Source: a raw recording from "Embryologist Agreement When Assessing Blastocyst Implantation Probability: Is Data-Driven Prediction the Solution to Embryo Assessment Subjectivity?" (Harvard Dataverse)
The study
Each recording follows one human IVF embryo in a microwell. Embryologists and a model graded the videos for implantation probability, and three embryologists also gave morphology scores. There are no treatment or control groups, and this embryo's grades and outcome are not given.

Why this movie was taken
It is one recording of the collection, not chosen for what it shows, so it may be uneventful. Label-free transmitted light (grey), one focal plane, time-lapse incubator (EmbryoScope-type, inferred). The large ring is the wall of the well. 473 frames, about 15.0 min apart, from 1.1 h to 119.2 h on the instrument's clock; zero is not stated (inferred: insemination). Frame 100 = 25.9 h, 200 = 50.8 h, 300 = 75.9 h, 400 = 101.0 h. Pixel size, insemination method and culture conditions are unknown; no stimulus is recorded. The 469 source frames were resampled to even steps, so an occasional frame repeats; black frames 341-342 are an acquisition gap. Made from compressed video, shrunk to 360 px, corner labels blanked, fixed contrast, no registration; abrupt whole-field changes of position, focus or brightness are probably from the instrument or dish handling.

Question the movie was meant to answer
How does this embryo's appearance change over the recording, when, and what could an observer use to grade it?

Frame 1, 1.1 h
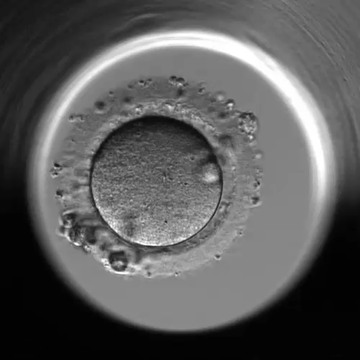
A human egg in its first recorded hour, probably just inseminated or injected, is beginning or about to begin the change from oocyte to embryo. It is one large cell, inside a glycoprotein coat, the zona pellucida, with a fringe of corona and cumulus remnants still attached: rounded cells and granules, with faint radial streaks in the surrounding matrix.

In fertilized human eggs generally, sperm entry triggers calcium oscillations, cortical granule release and completion of meiosis II. A second polar body leaves, two pronuclei form and later break down, and cleavage runs on stored maternal products until the embryonic genome takes over around the four- to eight-cell stage. Compaction and a fluid-filled blastocyst follow. With no treatment applied, the movie tests how far and how regularly this egg completes that programme; pronuclei, division timing, symmetry, fragmentation and blastocyst form are what a grader could use.

At present the egg is undivided and round, its cytoplasm is finely and evenly granular, and it nearly fills the zona, leaving little perivitelline space. No pronuclei are visible, as expected this early, so fertilization is unproven. A smooth relief at one edge may be an out-of-focus polar body, though a cortical bulge or vacuole is possible.

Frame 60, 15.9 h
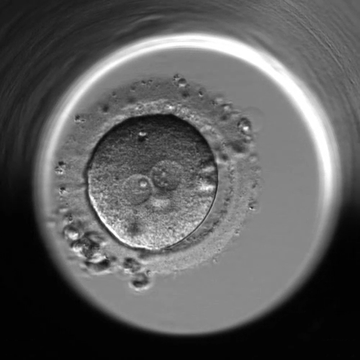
The egg has become a zygote: two pronuclei now lie side by side near its centre, strong evidence of normal two-pronuclear fertilization. One is faint at 6.9 h and distinct by 7.4 h, nearer the probable polar bodies; the other appears deeper by 9.1 to 9.4 h. They then swell and draw together until they touch or overlap. In human zygotes generally, sperm-aster microtubules and dynein bring the parental genomes together, while nuclear import and chromatin decondensation enlarge the pronuclei. The first one's position hints that it is maternal, but parentage cannot be told here.

Their nucleolar precursor bodies differ: one pronucleus goes from two adjacent bodies, still separate at 14.9 h, to one large one, probably by fusion, while its partner keeps several small, scattered bodies. Graders score this asymmetry, though its predictive value is debated.

The relief at the edge is two neighbouring patches by about 6 h, favouring two polar bodies and thus completed meiosis II, although extrusion itself was not resolved. A smooth patch below the pronuclei, faint at 3.6 h and persistent since, may be a vacuole, a smooth-ER cluster or something out of focus; a third pronucleus is less likely but not excluded in one plane.

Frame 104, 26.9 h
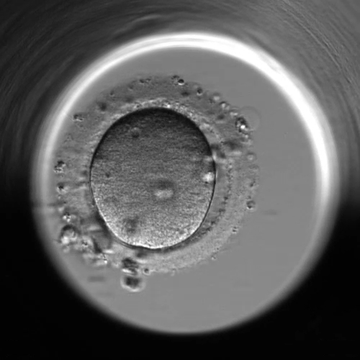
The zygote has entered its first mitosis and is probably close to cytokinesis. Both pronuclei stay in contact through 24.9 h, one with a single large nucleolar body and the other with a few scattered ones, and both are gone by 25.1 h. This loss within about 15 minutes indicates synchronous pronuclear envelope breakdown, driven in cells generally by CDK1-cyclin B phosphorylation of lamins and nuclear pores, which also disassembles the nucleolar bodies. The chromosomes and spindle have no visible contrast here.

By 26.9 h, about two hours later, the round cell has become oval, narrowing at its flanks, without a furrow. Such elongation fits anaphase, when separating spindle poles and cortical actomyosin reshape the cell. The long axis lies about 60 to 70 degrees from the former line between the pronuclei, which would fit spindle poles formed along their interface, but other work disagrees on how pronuclear alignment sets this axis (PMC6814755), and one plane cannot prove it.

The smooth patch outlasts both pronuclei, so a third pronucleus is now unlikely; a vacuole, smooth-ER cluster or out-of-focus structure remains possible. Breakdown time is useful for grading.

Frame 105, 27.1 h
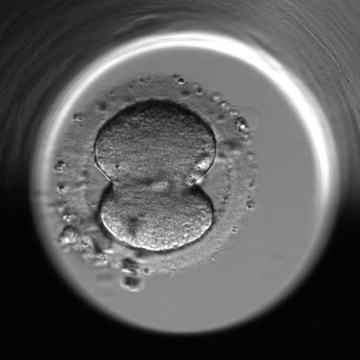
The zygote is now in cytokinesis: within about 15 minutes a furrow has cut in from both flanks at the narrowed waist, supporting the earlier anaphase reading. In animal cells generally, the anaphase spindle midzone activates RhoA at the equator, and an actomyosin ring then draws the membrane inward. That ring and the spindle remain invisible here. The cell also lengthens slightly along the division axis, and perivitelline space opens beside the furrow.

Granular cytoplasm is still continuous across a neck roughly two-thirds of the cell's width, so this is not yet a two-cell embryo. Ingression looks bilateral and no fragments are apparent. One future blastomere appears slightly larger, but final symmetry cannot be scored from an incomplete cut in one plane.

The two probable polar bodies lie beside one end of the furrow, as is common at first mammalian cleavage. The persistent smooth patch sits in the neck; because it predates mitosis, it is unlikely to be the spindle midzone.

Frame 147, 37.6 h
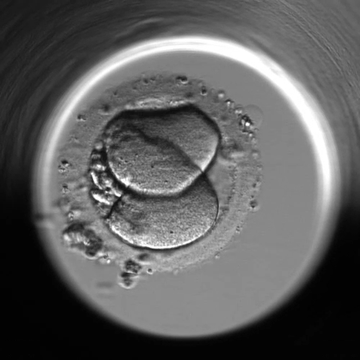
The embryo completes first cleavage quickly, then spends the rest of the interval at two cells. A partition separates the daughters by 27.4 h, about 15 minutes after the furrow was first seen, and two blastomeres are still present at 37.6 h. The two-cell stage has therefore lasted at least ten hours, which argues against direct cleavage from one cell to three.

First cleavage was uneven. The upper blastomere is modestly larger, and fragments appear by 27.6 h at the furrow end opposite the probable polar bodies, soon gathering into a tight cluster. Fragments generally arise by membrane blebbing around mitosis; whether these contain chromosomes is unknown. They persist, spreading beside the cells by 37.6 h. A clear lobe beside the upper blastomere from about 27.6 h is gone by 30 h, either resorbed or out of plane. A pale disc in that cell at 28.4 h is probably its re-formed nucleus.

From about 36.6 h the blastomeres slide over each other until their outlines cross. The curved line inside the upper cell at 37.6 h is the lower cell's edge seen through it, so overlap can be mistaken for a third cell. The upper margin also flattens, possibly as the cells prepare to divide. Fragmentation and unevenness would lower a morphology score.

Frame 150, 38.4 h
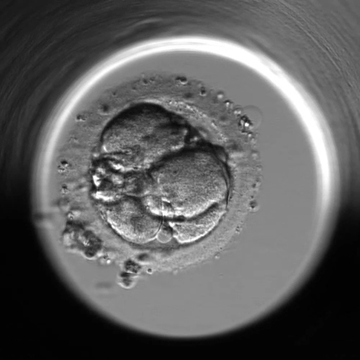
The embryo passes from two cells to about four in a near-synchronous second cleavage. Small notches mark both blastomeres at 37.9 h. By 38.1 h a partition splits the lower cell, while the upper one is deeply indented but not clearly parted; by 38.4 h its daughters have separated too. The two-cell stage thus lasted between ten and eleven hours.

Both nuclei probably entered mitosis close together, each spindle then positioning its own furrow. A gap of about 15 minutes between the two divisions is generally considered favourable for grading.

Fragmentation looks worse, however. Fragments now reach between the cells, and a small clear sphere has appeared in the cleft between the lower daughters, probably a membrane bleb shed during cytokinesis. Overlap prevents firm scoring of symmetry or a tetrahedral arrangement.

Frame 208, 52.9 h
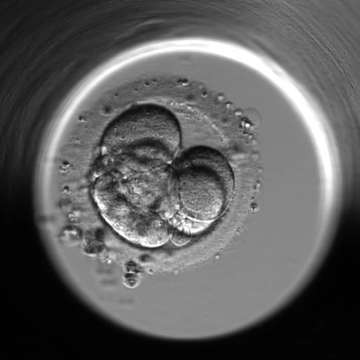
The embryo holds at four cells for about 14.5 hours, then begins its third round of cleavage between 52.6 and 52.9 h. After the second divisions its blastomeres rounded and repacked by 40.9 h, then barely changed through 50.4 h. A paler, smoother disc in the large front cell from about 45.6 h is probably an interphase nucleus. In human embryos generally, cells replicate DNA during this pause and the embryonic genome begins its main activation.

The disc is no longer seen from 51.1 h, as nuclear envelope breakdown would produce, although the cells shift at the same moment. The front cell stays whole through 52.6 h, and by 52.9 h it is gone: a smaller round cell overlies the right-hand blastomere, and a new domed outline lies centrally. These are probably its two daughters, giving at least five cells; the upper blastomere still looks undivided. So long a four-cell stage argues against rapid, irregular cleavage.

Fragments persist throughout the pause. Fewer are distinct now, but the new cells may hide them, so resorption is unproven. The clear sphere remains in its cleft.

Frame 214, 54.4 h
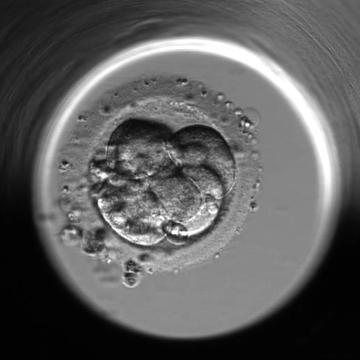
The embryo continues its third, asynchronous round of cleavage and now has at least six cells. The upper blastomere stays single and rounded through 53.9 h. By 54.1 h two smaller, overlapping outlines occupy its place, so it probably divided within one interval, along an axis tilted toward the viewer. The upper margin also withdraws from the zona, as expected when one large sphere becomes two stacked, smaller cells.

This division follows the front cell's by a little over an hour. The two are probably sisters from the upper blastomere of the two-cell stage, so divisions are less synchronous than at second cleavage, and the other two four-cell blastomeres have not visibly divided. Differences in cell size, checkpoint timing or genome activation could contribute, but none can be read here.

Meanwhile, the central cell becomes a distinct round outline by 53.9 h, overlapping the small right-hand cell, which supports their being the front cell's daughters. The right blastomere slides up against the upper pair, probably by repacking rather than compaction, since boundaries stay sharp. Fragments persist at the left margin and in the lower right cleft, so resorption now looks less likely.

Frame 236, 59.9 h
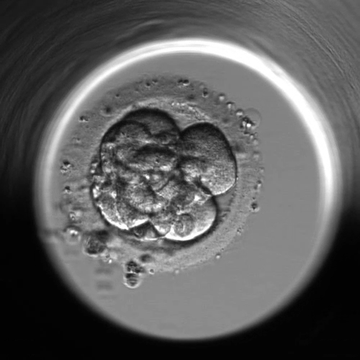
The embryo continues its third cleavage and probably reaches at least seven cells. After repacking, the main change comes between 57.6 and 57.9 h: the broad lower-left blastomere loses its continuous rounded margin, a boundary crosses its territory, and a partly hidden outline appears below a new notch. This fits division into overlapping daughters, although cell shifting could contribute.

The upper daughters slide sideways over the same period and now show two distinct contours, supporting their earlier, stacked division. The large right blastomere still looks single and may be the last to divide, prolonging the asynchrony.

Deep outer indentations and sharp arcs argue against compaction; in human embryos generally, E-cadherin adhesion and cortical contractility flatten these contacts later. The clear sphere slips behind or beneath the lower-right cell from about 55.9 h and is lost by 57.1 h. A round disc shows in that part of the cell from 57.4 h, with a smaller one beside it from about 58 h. Their place and timing suggest that one may be the displaced sphere, but a nucleus or vacuole is possible. Crowding by 59.9 h prevents an exact cell count or firm fragmentation score.

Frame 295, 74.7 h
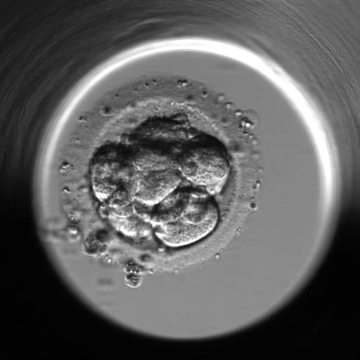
The embryo spends about fourteen hours mostly repacking its blastomeres, then resumes cleavage at the very end, reaching roughly eight or more cells. The large right blastomere keeps one broad contour through 74.2 h, although several round discs, perhaps vacuoles or overlying blebs, collect inside that contour from about 71 h. At 74.4 h a smaller round cell abruptly takes its place, in front of a pale, smooth crescent. The crescent is probably its overlapping sister, though a clear bleb is possible. This cell would then have divided more than 20 h after the first of its third-round neighbours.

The discs in the lower-right cell stay to 67.2 h, one with a darker centre at 62.4 h, which could be a nucleus, though a displaced fragment is not excluded. They become indistinct by 69.7 h, and dark bands then cross the cell. Its outer margin stays single and unnotched through 74.7 h, so the bands are probably overlap with a neighbour, not a completed division.

The upper margin flattens from 64.9 to 69.7 h, but the cells are sharply domed again by 74.7 h, so stable compaction has not begun. Fragments persist at the left and now crown the upper cell, keeping the morphology score down.

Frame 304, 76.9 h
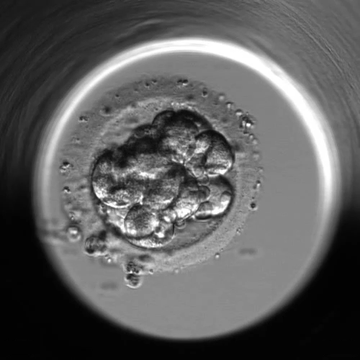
The embryo enters a burst of cleavage, probably mostly its fourth round, with roughly ten or more cells likely by 76.9 h, though overlap prevents a firm count. The broad lower-right blastomere parts into two domed cells between 74.9 and 75.2 h, with a clean cleft between them.

Both products then appear to subdivide. A boundary crosses the right one by 76.2 h, and a smaller round outline sits in front of the lower one by 76.7 h. About an hour is too short for a normal cell cycle, so the broad cell may have hidden a second blastomere; irregular cleavage, or large blebs and overlap mimicking new cells, are alternatives. The upper-right cell also resolves into overlapping outlines by 76.2 h, fitting another division.

New clear blebs collect in the lower-right cleft by 76.7 to 76.9 h, probably shed during these divisions, while the cells pull away from the zona there. Sharply domed margins show that compaction has not begun, and the added fragmentation would lower the grade.

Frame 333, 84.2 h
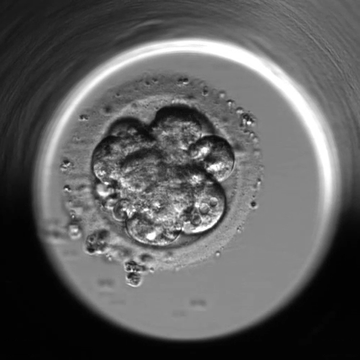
The embryo is probably starting to compact while some outer cells still divide. From 78.2 to 81.7 h the blastomeres in its middle lose their separate outlines and become one broad granular mass. In human embryos generally, E-cadherin contacts and cortical actomyosin flatten cells together at this stage; overlap or a focus shift could mimic part of this.

Compaction is partial. Outer cells stay domed, and two distinct round cells appear at the upper left by 82.9 h, probably from division or emergence from behind the mass. By 84.2 h they broaden against their neighbours, and the lower-right cell spreads onto the mass, narrowing the clefts there.

The small round outline in front of the lower blastomere is gone by 77.4 h, leaving one oval cell, so its apparent division at 76.7 h was probably overlap, blebbing or failed cytokinesis. The boundary in its right-hand neighbour outlasts it, which makes that division more credible.

Small clear discs in the lower-right cell at 84.2 h may be vacuoles or overlying fragments. Fragments at the lower-left margin remain outside the mass; such exclusion would lower a morula grade.

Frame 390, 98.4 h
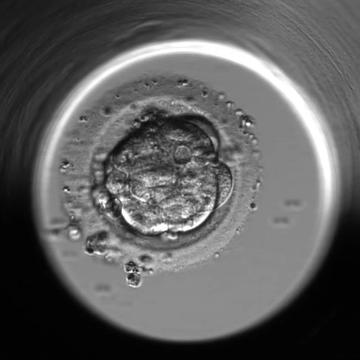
The embryo completes most of its compaction and is now a morula. The upper-left cells flatten into the central mass by 88.9 h, and by 91.2 h most cell outlines have merged. By 98.4 h the mass is rounder and tighter, with more perivitelline space around it, consistent with adhesion and cortical contractility pulling the cells together.

Progress is not steady. The lower-right cell joins the mass by 91.4 h, rounds up again abruptly at 91.7 h, stays domed for about five hours, and is smooth once more by 98.4 h. The upper-right cell, spread as a pale crescent since about 85 h, contracts into a round, granular body from 92.4 h and has spread back into a thin crescent by 98.4 h. Mitotic rounding is possible, but such long rounding fits temporary loosening or shifting contractility better.

At least one right-hand cell stays outside, and fragments lie excluded at the left and top. Such partial compaction would lower a morula grade; in another study excluded cells often lacked chromosomes (PMC5575028), which is untestable here.

A smooth disc within the mass from about 96.5 h may be a vacuole, since outer cells carried similar ones from 85 to 94 h; a nucleus or early fluid pocket is possible. No blastocoel is established.

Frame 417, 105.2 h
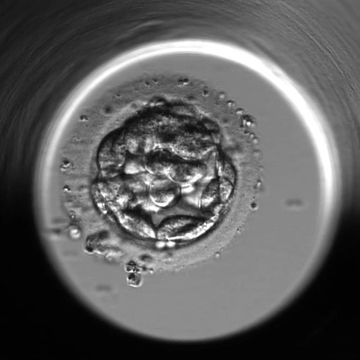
The embryo has begun cavitating and is becoming an early blastocyst. It is still a mostly solid morula through 100.7 h. Its inner cell borders sharpen by 101.7 h, smooth bright gaps separate cells by 102.9 h, and by 105.2 h a clear, angular space lies between rounded inner cells and lens-shaped cells lining the lower wall. In mammalian embryos generally, outer cells seal with tight junctions and pump sodium inward through Na+/K+-ATPase, drawing in water; in mouse, many small pockets merge into one blastocoel. The scattered gaps here fit that, though one plane cannot show whether they connect.

The embryo also widens, taking up much of the perivitelline space, without obvious zona thinning. The lower lining cells are probably early trophectoderm. The denser upper cells may include inner cell mass, but cannot yet be assigned.

The smooth disc blurs at about 101 h, and a rounded outline with a small bright centre lies in its place to about 104 h, perhaps the same vacuole. The clearest space opens elsewhere, by the lower wall, so the disc was probably not its seed. The excluded right-hand cell now lies against the wall, possibly incorporated. Cavitation onset, roughly 102 to 105 h, is useful for grading.

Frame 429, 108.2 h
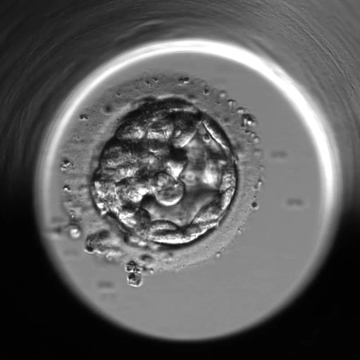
The embryo is enlarging its blastocoel and gathering it toward one side, so it is now clearly an early blastocyst. A clear pocket opens beside the right wall by 106.2 h and widens while a faint partition still separates it from the lower space. By 108.2 h one broad cavity seems to run from the upper right to the floor. Meanwhile, a bright gap among the left-hand inner cells fades by 106.7 h. Small lumens losing fluid to a larger one, as in mouse embryos, would explain both, though overlap or focus could hide a gap.

The upper-right cells change from domed to a thin plate by 106.7 h and then lie flush with the zona, as trophectoderm stretched by fluid pressure would. Total diameter barely grows, so the cavity gains room mainly by cell flattening and displacement.

The denser cells gather to the left and probably include inner cell mass. A round cell still protrudes into the cavity, however, and its lineage is unclear. With the cavity below half the section, this would grade as early.

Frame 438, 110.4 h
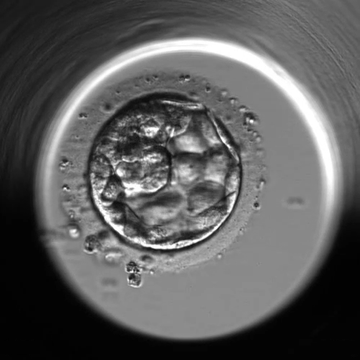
The embryo is expanding into a blastocyst while its inner cells gather into a tighter mass. The round cell protruding into the cavity joins its neighbours by 108.7 h, closing the dark cleft above it. A domed lobe remains below until 109.2 h, then flattens by 109.7 h, leaving a smooth border. Adhesion and cortical tension probably draw these cells together; this mass is now the best inner cell mass candidate, though its lineage is unproven.

Unlike in the previous interval, the whole embryo now grows, by roughly 5 to 8% in diameter. Its indented left margin fills out against the zona by 109.7 h, and the domed floor cells become thin and angular. Fluid pressure stretching a sealed trophectoderm would explain both. Broad patches with dark borders across the cavity are probably out-of-focus trophectoderm cells on its wall.

The cavity now occupies about half the section, supporting a higher expansion grade, but definite zona thinning cannot be judged.

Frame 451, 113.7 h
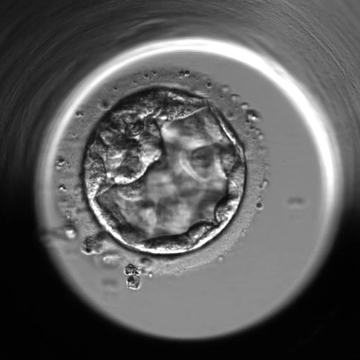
The embryo keeps expanding as a blastocyst, without visible collapse. Its diameter rises steadily by roughly 7%, or a little over a fifth in volume if spherical, and remnants attached outside the zona move outward on all sides. Fluid pressure is therefore now probably stretching the coat itself, although thinning is still hard to measure.

The inner mass changes from a bulging dome to a flatter cap against the upper-left wall. The wedge-shaped cell beside it is drawn out by 112.7 h, leaving a thin, taut lining, as expected when trophectoderm is stretched. A round outline in the mass at 110.9 to 111.4 h then blurs; it could be a rounded cell or a vacuole. Just below the mass, a small round, granular body comes into view by 113.4 h, either a cell on the cavity wall or one loosely attached to the mass.

On the lower-right wall, a lens-shaped trophectoderm cell is sharply outlined through 113.2 h; by 113.7 h two domed cells occupy its place. This probably reflects division, though shifting or overlap could mimic it.

The cavity now exceeds half the section, favouring a full-blastocyst grade.

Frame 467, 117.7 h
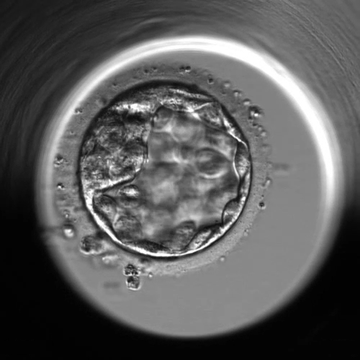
The embryo keeps expanding, and its inner cells pull together into a clearer inner cell mass. Diameter grows another 5% or so without collapse. Attached remnants move outward less than the embryo's edge, so the zona and its surrounding matrix are probably thinning under fluid pressure, although the zona's own thickness is hard to measure.

The inner mass shows lumpy, separate outlines through 114.9 h, then gains a smooth border by 115.7 h and rounds into a compact dome by 116.9 h. Adhesion and cortical tension probably drive this. By 117.7 h the dome broadens and its cleft with the upper wall closes, so the flatter cap noted earlier was not a lasting shape.

Distinct cells become clearer around the wall: several domes on the floor from 114.4 h, a wedge at the upper right by 115.7 h, and rounded cells on the wall below the inner mass from about 117.2 h. Trophectoderm proliferation fits, but focus or cell shifting could contribute. The small round body just under the inner mass stays in place throughout without visibly dividing, so it is not simply a cell passing through mitosis. A cohesive inner mass and more numerous wall cells would favour the blastocyst grade.

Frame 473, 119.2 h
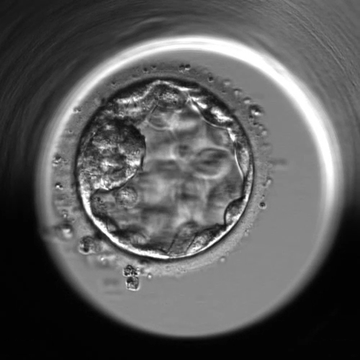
The embryo ends the recording as a still-expanding blastocyst whose inner cell mass is pulling into a compact ball. Until 118.2 h the mass runs broadly into the upper wall; by 118.7 h it rounds up and the cleft above it reopens, so the closure at 117.7 h was temporary. Adhesion and cortical tension among its cells probably drive this. A granular cell stays behind on the upper wall, linked to the mass by a thin strand, perhaps stretched trophectoderm.

Diameter grows another 3% or so without collapse, while attached remnants move less, again suggesting that the coat thins. The upper-right wedge flattens by 118.2 to 118.4 h, as stretched trophectoderm would.

The round body below the mass, in view since 113.4 h, is sharply focused as a granular sphere by 118.4 h and remains undivided. Nearly six hours in one place makes ordinary mitotic rounding unlikely; a loosely attached cell, a dying cell or a rounded wall cell near the focal plane is possible.

A grader could credit the large cavity, cohesive inner mass and many wall cells, against earlier fragmentation and uneven compaction. No hatching is visible, and implantation potential remains unproven.

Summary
A fertilized human egg divides without growing, then its cells adhere, seal an outer layer and pump fluid inward to form a blastocyst. This egg showed one pronucleus by 7.4 h and two by 9.4 h; both were present at 24.9 h and gone by 25.1 h. It was in cytokinesis at 27.1 h, had two cells by 27.4 h, and reached about four at 38.1–38.4 h in a nearly synchronous second cleavage. Third-round divisions began at 52.6–52.9 h and spread to about 58 h, with a probable late divider at 74.4 h; a burst of further divisions followed by 77 h, with persistent fragments. Compaction began at about 78–84 h, partly reversed at 91.7 h, and was mostly complete by 98.4 h, leaving fragments and at least one cell outside. Fluid spaces appeared at 102–105 h and became one broad cavity by 108.2 h. Diameter then grew by somewhat more than a fifth by 119.2 h, an increase of about 1.8-fold in volume if spherical, without visible collapse. Inner cells drew into a compact mass while wall cells stretched, as expected of trophectoderm under fluid pressure. The molecular drivers are known from other work and were not visible here.

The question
The movie answers the question partly: changes in appearance and their timing are clear, but implantation potential is not. Favourable features are two pronuclei (9.4–24.9 h) lost within about 15 minutes of each other, no direct cleavage from one cell to three, near-synchronous second cleavage (38.1–38.4 h), cavitation by 105.2 h, and an expanded blastocyst with a cohesive inner mass (119.2 h). Unfavourable features are uneven first cleavage with fragments (27.6 h onward), asynchronous later divisions (52.9–75.2 h), crowding with fragments (74.7 h), and incomplete compaction (84–98 h). Overlap in one plane prevents firm cell counts, fragmentation percentages or trophectoderm grading. No hatching is visible, and neither grades nor outcome are available.

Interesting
1. The embryo formed a cavity despite fragments and cell exclusion at compaction, and no large excluded cluster is distinct at 119.2 h. It may have shed abnormal material, reincorporated it, or compressed it out of view. The course is clear, but the fate of the material is uncertain. Membrane labelling with three-dimensional imaging, then single-cell sequencing of excluded and retained cells, would test this.

2. The inner mass alternately flattened and rounded (113.7–118.7 h), ending with a thin strand to a cell on the upper wall. Shifting adhesion or contractility could explain the shape changes, and the strand could be a cellular bridge or stretched trophectoderm. The shape changes are moderately certain; the strand's nature is not. Focal stacks, actin and E-cadherin imaging, and myosin inhibition in donated embryos would help.

3. One round body just below the inner mass was in view from 113.4 h, sharp by 118.4 h and still undivided at 119.2 h. Nearly six hours is long for mitosis, so it could be a loosely attached cell, a dying cell or a rounded wall cell. Its persistence is fairly certain; its identity is not. Longer imaging with focal stacks and DNA and caspase labels, then lineage staining, would distinguish these.

